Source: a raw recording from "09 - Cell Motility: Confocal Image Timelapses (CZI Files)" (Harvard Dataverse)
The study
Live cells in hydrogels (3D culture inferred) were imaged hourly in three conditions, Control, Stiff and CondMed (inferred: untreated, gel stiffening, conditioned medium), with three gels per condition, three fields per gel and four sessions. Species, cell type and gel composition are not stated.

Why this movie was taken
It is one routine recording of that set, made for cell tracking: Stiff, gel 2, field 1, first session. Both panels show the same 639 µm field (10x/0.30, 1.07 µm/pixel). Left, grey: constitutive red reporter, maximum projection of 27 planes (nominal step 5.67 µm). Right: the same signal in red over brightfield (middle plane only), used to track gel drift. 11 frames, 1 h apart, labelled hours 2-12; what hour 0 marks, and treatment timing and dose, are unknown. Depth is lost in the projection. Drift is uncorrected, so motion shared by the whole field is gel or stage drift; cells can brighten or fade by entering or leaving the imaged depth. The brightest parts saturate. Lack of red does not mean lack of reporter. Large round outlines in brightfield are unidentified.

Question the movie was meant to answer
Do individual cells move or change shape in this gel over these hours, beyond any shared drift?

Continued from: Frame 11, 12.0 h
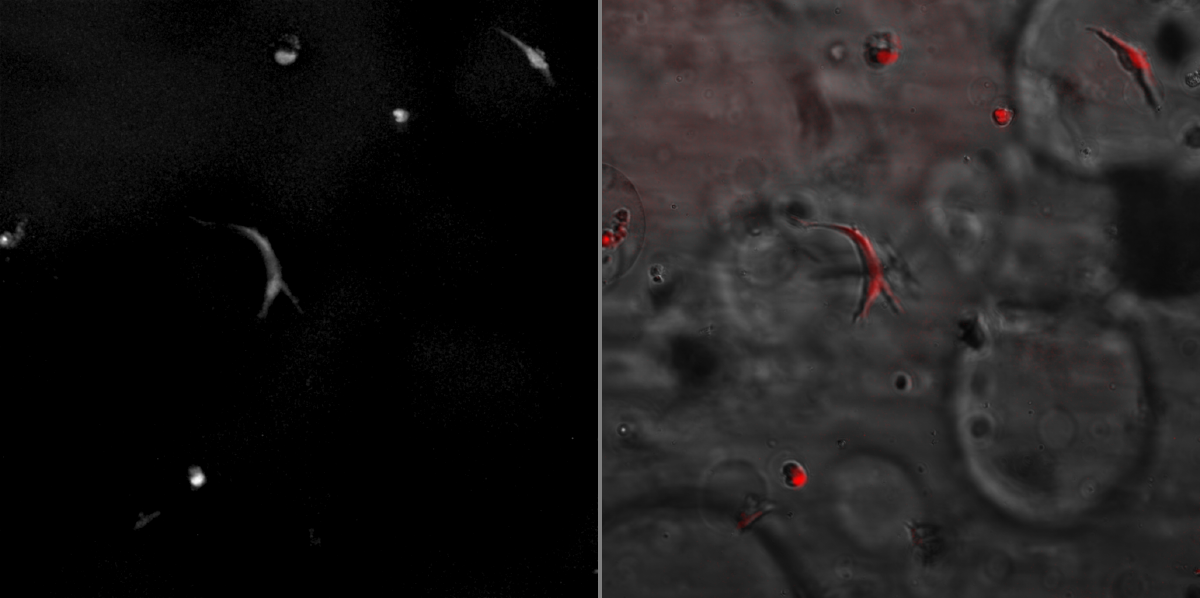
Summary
Sparse cells sit in the gel in two states: spread, presumably anchored by adhesions under actomyosin tension, or compact. The constitutive reporter marks cell bodies, not changes of state. The branched cell keeps its bend, long process and two-pronged fork from 2 to 12 h; its parts move together each hour, and the shorter-looking process at 10 h reflects dimming, because brightfield still shows it. Branched and compact cells alike move roughly 20-26 µm overall. Their shared path reverses after 3 h, as drift would.

Among compact cells, the lower-left one changes shape most clearly: a bulge appears at 5 h and becomes less distinct by 6 h, and from 8 h its two-lobed outline is nearly stable. From 6 h the reporter slips to the same side of several brightfield bodies, by about 2-8 µm by 12 h, so later one-sided reporter is mostly mismatch. The cell beside the large outline fades from its peak at 4 h to nothing detectable by 12 h, and the brightest cell loses about three quarters of its reporter between 9 and 12 h; both bodies remain. Meanwhile a spindly cell, an edge object and a low dark body gain reporter. A second spread cell appears at 11 h as a dark, possibly bubble-like body clears; it was probably uncovered, not newly spread.

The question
No cell that can be followed throughout shows sustained migration beyond drift. The 2, 5, 7, 10 and 12 h frames show this best: the branched cell and compact cells keep their spacing within about 9 µm, over distances of 140-460 µm. The clearest individual shape change is in the lower-left cell (4-7 h), through blebbing or rotation. Changes in the cell beside the outline are confounded by fading and overlay mismatch. The movie answers partly: fairly clearly against large movements, poorly for small protrusions, depth motion or changes between hourly frames. It cannot attribute the immobility to stiffening: in two control fields of the same set, the cells that could be tracked throughout also keep their places apart from shared drift.

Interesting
1. Spread cells may favour interfaces or cavities. The second spread cell lies within a large round outline at 12 h, and the faint spindly cell beside a curved edge. Local surfaces might permit spreading that the bulk gel restricts. Confidence is low, because depth is lost; unprojected stacks with labelled gel would test it.

2. Fading compact cells may be leaving the imaged depth rather than dying. The cell beside the large outline fades between 4 and 11 h and the brightest from 10 h, while other cells brighten and the reporter slips from brightfield, as slow axial drift or tilt of the gel could produce. Leakage from a failing membrane would also leave a dark body behind, and one round cell in a control field fades in place too. Confidence is low to moderate for depth. Refocused stacks with a membrane-impermeant dye and caspase sensor would distinguish these.

3. Granular reporter may mark fragmentation or vesicle-rich cells. The brightest cell's grains are distinct at 2-9 h and fade together with its core by 12 h, whereas the edge object's grains look coarser and brighter from 8 h as drift brings it into view. Confidence is low, as drift and depth affect both. High-resolution stacks with nuclear, lysosomal and apoptosis markers would help.

